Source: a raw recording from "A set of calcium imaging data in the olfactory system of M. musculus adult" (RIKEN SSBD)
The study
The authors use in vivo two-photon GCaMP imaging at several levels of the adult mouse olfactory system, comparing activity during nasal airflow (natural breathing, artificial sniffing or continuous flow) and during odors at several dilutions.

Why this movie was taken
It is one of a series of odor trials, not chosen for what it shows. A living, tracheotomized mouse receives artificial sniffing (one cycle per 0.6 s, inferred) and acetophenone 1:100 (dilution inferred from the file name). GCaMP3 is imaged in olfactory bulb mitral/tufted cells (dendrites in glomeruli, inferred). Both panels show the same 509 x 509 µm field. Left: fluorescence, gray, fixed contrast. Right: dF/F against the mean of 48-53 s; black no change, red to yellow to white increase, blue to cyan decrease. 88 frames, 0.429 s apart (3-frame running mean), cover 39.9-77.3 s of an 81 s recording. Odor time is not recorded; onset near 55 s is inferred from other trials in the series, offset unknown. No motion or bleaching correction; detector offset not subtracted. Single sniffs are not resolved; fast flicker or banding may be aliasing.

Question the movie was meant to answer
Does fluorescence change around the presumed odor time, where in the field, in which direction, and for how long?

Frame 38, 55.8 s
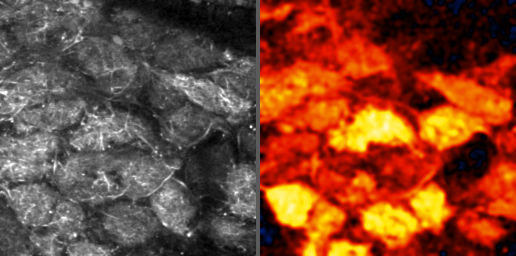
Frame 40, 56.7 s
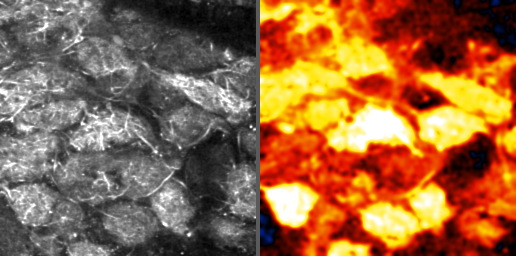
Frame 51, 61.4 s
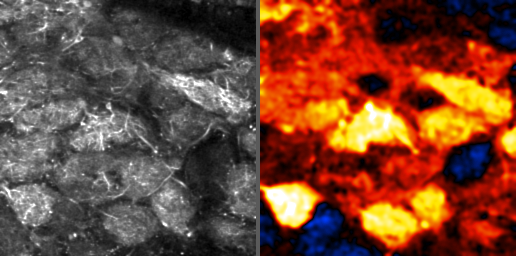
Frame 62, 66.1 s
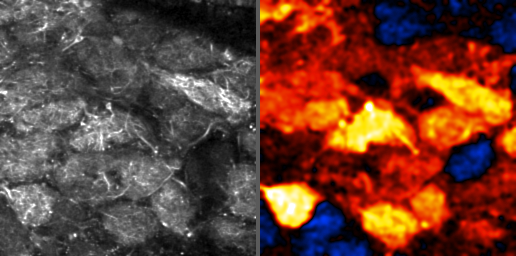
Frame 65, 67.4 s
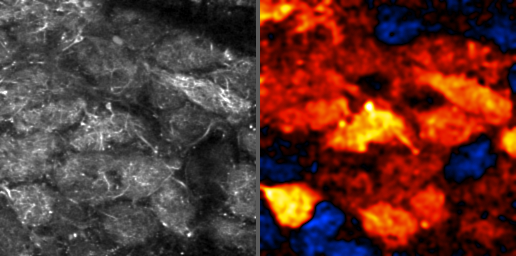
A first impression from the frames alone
Three-phase response: brief excitation, silence or slight suppression during odor, then a rise at offset. Seen: the patch is weakly raised at 55.8-56.7 s, falls to reference by 58.0 s while its surroundings stay high, is at or slightly below reference until about 66-67 s, then is raised at 68.3-69.6 s. The notes call it silent before its late rise, which misses the first phase. Inference: fast feedforward excitation may be overtaken by inhibition and then released. The early and late phases could include light from the upper round glomerulus, but the intervening fall beside active tissue is hard to explain by scatter.

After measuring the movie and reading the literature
One glomerulus fires, falls silent, fires again
During about 12 s of odor, one small patch in the mouse olfactory bulb brightens for about two seconds, drops back to its resting level while most of its neighbours stay bright, then brightens again as they switch off, and it does so in all three repeats from one animal.

Not testable here: whether the patch is a separate glomerulus in depth, and what causes its response. What follows concerns one patch, in three trials, in one animal.

A small patch just below the upper round glomerulus behaves unlike its surroundings. At presumed acetophenone onset it brightens by about a quarter, peaking at 56.7 s. It falls to within 3% of rest by 58.4 s while its immediate surroundings remain about 40-55% up. It stays at rest for some eight seconds and rises again by 17-23% at 68.7 s, as the strongly driven central glomerulus shuts down. The three trials give nearly the same curve, with independent noise. The first reader's description is right.

The main worry is stray light: the neighbouring glomerulus has the same early peak and late rise, and subtracting the surrounding ring removes both of the patch's rises. But that subtraction also turns a flat mid-odor signal into -26%, so it removes too much. Nor does any constant mixture of neighbouring signals fit. I therefore asked whether the change follows the patch's own labelled structures. Diffuse light adds evenly; real calcium change brightens bright structures most. In 3 of 3 trials the early and late changes follow local structure (slopes 0.20-0.33 and 0.15-0.30), beyond about 390 displaced-structure placements per trial, whose 95% ranges stay within 0.13, and robust to spatial trends and halo light. A second patch, silent until offset, shows what stray light looks like: a small early rise with negative slope. So the patch's own dendrites very probably contribute to both rises.

Suppression below rest is weaker. Raw mid-odor fluorescence is only 1-2% under baseline, within noise. The structure slope turns negative in all three (-0.13, -0.17, -0.07), but clearly in two; the pre-odor slope in the third was already +0.11, showing drift of similar size. It is plausible, since another glomerulus here goes from +60% to about -12%.

The running mean blurs timing by about 0.4 s but cannot create the sequence; the image is a single plane.

Seen: three phases, repeatable, tied to local structure. Inferred: a separate glomerulus, suppression, odor offset near 66-67 s. Untested: mechanism. Inhibition and release is possible, but one glutamate study found that suppressed mitral/tufted calcium nearly always came with reduced glutamate, so changing input is an equal candidate.

The response type is known: 28 of 500 mitral/tufted glomerular measurements had both on and off responses. Biphasic input and rebound in juxtaglomerular neurons are also reported. What remains is the return to rest between the phases. The source paper was not located, so whether it plots this patch is unknown.

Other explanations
1. Early and late phases are mostly stray light from UG, with mid-odor inhibition (about 15%). For: UG has the same timing; late signal lies between UG (31%) and the lower border (7%); ring subtraction removes both rises. Against: structure-locked slopes surviving a halo covariate; contrast patch P2 shows early light with a negative slope; early profile is flat across P1. Even this rival needs a real drop inside P1.
2. UG dendrites crossing P1 (about 7%). Against: UG stays +26-29% in mid-odor while P1's bright structures do not; signs hold without the brightest quartile. P1 could still be a lobe of the same glomerulus with different cells.
3. Motion or focus shift (under 3%). The apparent 0.2-0.3 px shift is the same in frames 39-40 and in mid-odor, so it cannot produce a reversal between them.
4. Vessel or unlabelled cluster: unlikely as sole source. Baseline F of P1 (0.314) exceeds neuropil (0.25) and the dark zone (0.141).
5. Data handling: single optical plane, so no projection. The 3-frame running mean blurs times by about 0.4 s but cannot create three phases over 12 s. Smoothing and blur (4 um) are small against the roughly 60 x 35 um patch. The un-subtracted detector offset shrinks dF/F but cannot change its sign.

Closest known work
PMC8474650 (opened, passages read), the nearest: mitral/tufted output glomeruli; 28/500 measurements had both an on and an off response, 2/500 off only, 9/500 suppressed. Same: cell class, glomerular scale, on-plus-off type. Differs: passages read do not describe a return to or below rest between the phases; its figure was not seen. What is left as new is only that interval and its 3/3 repeat.
PMC8059884 (opened, passages read): glutamate input to mitral/tufted dendrites; biphasic excitation and suppression in 26/748 glomerulus-odor pairs; suppressed MT calcium nearly always matched by reduced glutamate. Same: both polarities in one glomerulus. Differs: glutamate sensor; no three-phase sequence in the passages read.
PMC3578271 (opened, passages read): juxtaglomerular OFF cells, rebound spiking after suppression (4/7 neurons), 2% of glomerular regions OFF. Differs: cell class; no initial excitation reported there.
PMC3610170 (opened, passages read): M/T glomeruli; offset responses in awake mice can come from sniff bursts. Differs: sniffing here is artificial (inferred).
PMC6397952 (abstract only): MT cells sensitive to odor increments or decrements.

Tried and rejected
Ring subtraction: makes the early phase negative (24 vs 67%) and the late phase about zero. Taken literally this meets the first reader's refutation criterion. I judged it over-subtraction because the ring includes UG's edge and it turns a flat mid-phase into -26%; that is a judgement, so the structure test was used instead. Constant-mix fit: fails. Search for similar pixels: P1 is the only region of at least 40 px with all three phases in all trials (early >8%, mid <3%, late >7%). A lower-left glomerulus (about x 59, y 233) goes from +60% to about -12% with no offset rise. Displaced-structure null, cubic trends, halo covariate and removal of the brightest quartile: early and late hold, mid marginal in one trial. Drift and duplicate trials excluded.

